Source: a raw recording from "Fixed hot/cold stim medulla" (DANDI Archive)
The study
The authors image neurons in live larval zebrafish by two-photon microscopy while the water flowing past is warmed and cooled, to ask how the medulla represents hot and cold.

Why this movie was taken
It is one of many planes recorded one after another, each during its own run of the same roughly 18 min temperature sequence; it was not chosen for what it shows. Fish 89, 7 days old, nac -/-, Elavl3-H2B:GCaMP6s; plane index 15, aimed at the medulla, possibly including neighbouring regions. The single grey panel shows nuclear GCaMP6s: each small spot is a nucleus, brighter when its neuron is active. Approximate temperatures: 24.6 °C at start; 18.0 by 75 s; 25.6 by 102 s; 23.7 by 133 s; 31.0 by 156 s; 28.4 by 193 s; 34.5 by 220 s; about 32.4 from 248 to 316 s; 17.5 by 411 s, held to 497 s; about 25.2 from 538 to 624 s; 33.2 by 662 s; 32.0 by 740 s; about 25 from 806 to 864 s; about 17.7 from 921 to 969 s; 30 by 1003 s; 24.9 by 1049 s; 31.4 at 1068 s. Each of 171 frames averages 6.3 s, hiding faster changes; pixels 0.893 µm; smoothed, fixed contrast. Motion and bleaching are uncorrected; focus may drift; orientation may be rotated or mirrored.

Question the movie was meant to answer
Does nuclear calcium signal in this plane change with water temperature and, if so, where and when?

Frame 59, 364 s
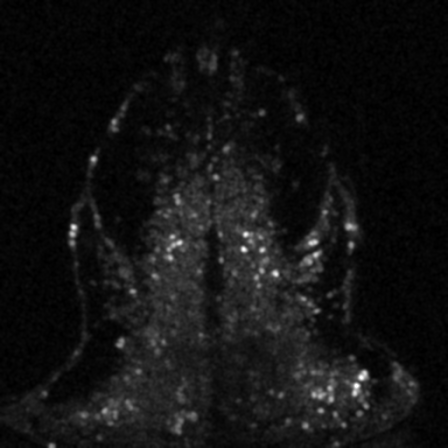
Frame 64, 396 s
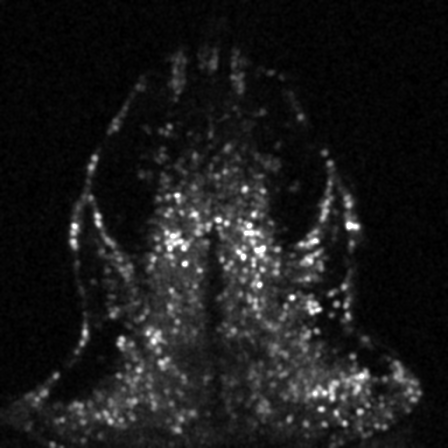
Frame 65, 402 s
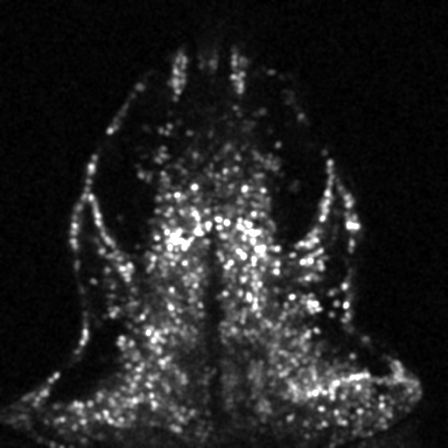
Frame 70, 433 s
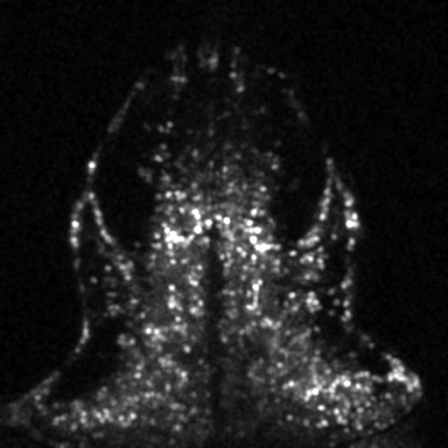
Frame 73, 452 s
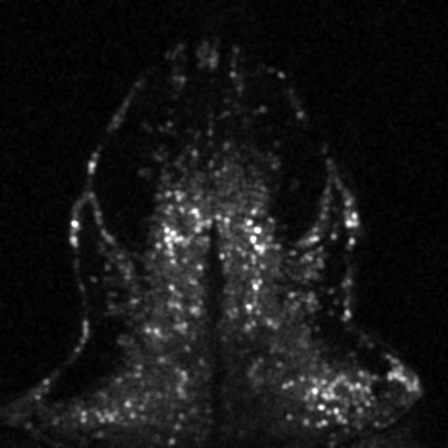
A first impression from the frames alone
Paired outer columns fire a brief bilateral burst late in cooling while the column between them stays flat. Seen: both outer columns brighten severalfold together at 396-421 and 905-924 s in place, and fall sooner than the medullary core; at 911 s they peak one average before it. The middle column barely changes, acting as a local control against focus or general brightening. They stay dim in the first cooling to about 18 °C, although later they light while water is probably still at 19-20 °C, so a fixed temperature threshold is insufficient. Inference: caudal motor or premotor cells in a cold-evoked bout, or cells following cooling whose gain depends on history.

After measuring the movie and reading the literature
Paired nerve-cell columns burst together in cold water
In one young zebrafish, two strips of nerve cells near the junction of hindbrain and spinal cord lit up together on both sides for about 25 seconds during the second and third coolings but only faintly during the first, as part of a wider burst of brain activity in the cold.

First the limits. No test here can identify the cells or show behaviour: there is no motor label and no fin or tail record. No second animal shows the columns, and one plane of this fish goes against the history claim.

The observation is real. At the caudal end of plane 15, two rows of nuclei about 27 µm either side of the midline light up together late in the second and third coolings, from about 1.2 to 7 times rest at frames 64-65 and to 11-12 times at frame 146. The group between them stays below 1.6 times overall, though one spot rises and its pattern drifts in the cold. Movement at onset is about half a pixel or less, and frames with more movement give no burst. Averaging and smoothing could not create the burst, but 6.3 s frames hide left-right alternation and true onset order. The core jumps as well: the two whole-field steps detected in this movie are these two events. The columns are the strongest part measured of a wider event, not an isolated one.

The first cooling reached 18 °C and stayed below 20 °C for about 20 s, yet the columns reached only 1.6-1.9 times rest against a core at 2.5. Of 11 responsive column spots, 10 were below half of both later responses; of 76 core spots only 14 were. A fixed temperature threshold fails.

Plane 13, a separate run, repeats this in 7 of 11 spots (core 5 of 78), and bursts again at frames 151-152 on the steady cold plateau, so active cooling is not needed. Two of its five whole-field events, one in the first cooling and one at 25 °C, recruit the columns little. Plane 16, which may cut the ventral edge of the same columns, shows the order effect in 0 of 10 spots and fires at 25 °C (frame 89) and in mild cooling (frame 132). So history dependence is only possible, confounded with time since imaging onset and with chance bouts.

Best reading (inferred): motor or premotor neurons recruited in cold-promoted bouts. Pectoral motoneurons form a column across this boundary (PMC2693931), though described as ventromedial; the inferior olive is a weaker alternative.

The dataset record says nothing of this and no paper was found. The nearest result opened is a hindbrain calcium surge on cooling to 11 °C (PMC8996001), which stays elevated during the cold. What is left as new is a paired caudal column bursting briefly near 18-20 °C in one fish. Deciding tests: motor-neuron labels, fin and tail recording, and reordered coolings in several fish.

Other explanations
1. Gain set by order or thermal history, as the first reader offered: 25 %. For: spot counts 10/11 and 7/11 in columns against 14/76 and 5/78 in the core of the same runs; coolings 1 and 3 have similar start, end and rate. Against: plane 16, 0/10; one fish; every run follows earlier runs, so the fish is never naive; order is confounded with time since imaging onset. The missing test, identical coolings in changed order in several fish, cannot be run here.
2. Chance bouts, absent in two first coolings: part of the main reading. With runs as the unit (2 of 2, or 2 of 3 with plane 16) chance is not excluded.
3. Fixed temperature threshold or tonic cold coding: 5 %. Against: no burst at 18-20 °C in cooling 1, decay during the 17.6 °C hold.
4. Generic cold calcium surge or temperature effect on GCaMP: 10 % as the whole explanation. For: PMC8996001. Against: 7-12 fold beside a middle ROI under 1.6 fold; ends during maintained cold.
5. Focus or motion artefact: 3 %. For: slow temperature-linked drift of up to about 4 px and pattern change in the middle group. Against: in-place bilateral rise, small shifts at onset.
6. Inferior olive: about 15 %; ventrolateral in mid-r8 (PMC2693931), but the columns lie beside the narrow cord in plane 13.
7. Non-neuronal tissue: about 5 %.
(These overlap and do not sum to 100 %.)

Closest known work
NEAREST: PMC8996001 (passages read): gradual cooling to 11 °C gives a calcium surge in larval pretectum and hindbrain, hindbrain earlier. Same: cold raises hindbrain calcium. Differs: colder, surge stays elevated during the cold. Left as new: brief bilateral bursts of a paired caudal column at about 18-20 °C, weak in the first cooling in 2 runs of one fish.
PMC2693931 (passages read): pectoral motoneurons in a column across the hindbrain/spinal boundary; inferior olive ventrolateral in mid-r8. Anatomy only, no temperature in the passages read.
PMC7607007 (passages read): pectoral-fin motor pool has hindbrain and spinal parts, myomeres 2-5. Anatomy only.
PMC10883660 (passages read): inferior olive visual responses; no temperature in the passages returned.
PMC6134141 (passages read): hindbrain cells recruited in visually evoked swimming; the general kind, not cold.
PMC4294643 (listing only, a check, not opened): nociception assay in larvae, a lead.

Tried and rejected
Focus and motion: rejected as the main cause from frame-to-frame shifts and flat middle ROI, though that control is imperfect. Saturation: negligible in the columns. Display scaling: contrast is fixed within each movie and I undid the gamma. Temporal averaging (15 raw frames to 6.3 s), smoothing and resizing cannot create a bilateral 7-12 fold rise in separate nuclei, and no projection was used; but they hide bout timing, onset order under 6.3 s and left-right alternation, so L-R r 0.994 does not prove synchrony, and the one-frame lead over the core is at the resolution limit. Fixed threshold and time below 20 °C: do not explain the missing burst. Weak overall drive in cooling 1: not sufficient. Core-removed correlation map shows many scattered column-like nuclei, so the columns are not uniquely active. Spot detection is by local maxima without motion correction, so spots are not verified single cells. Other-fish planes lack the columns.

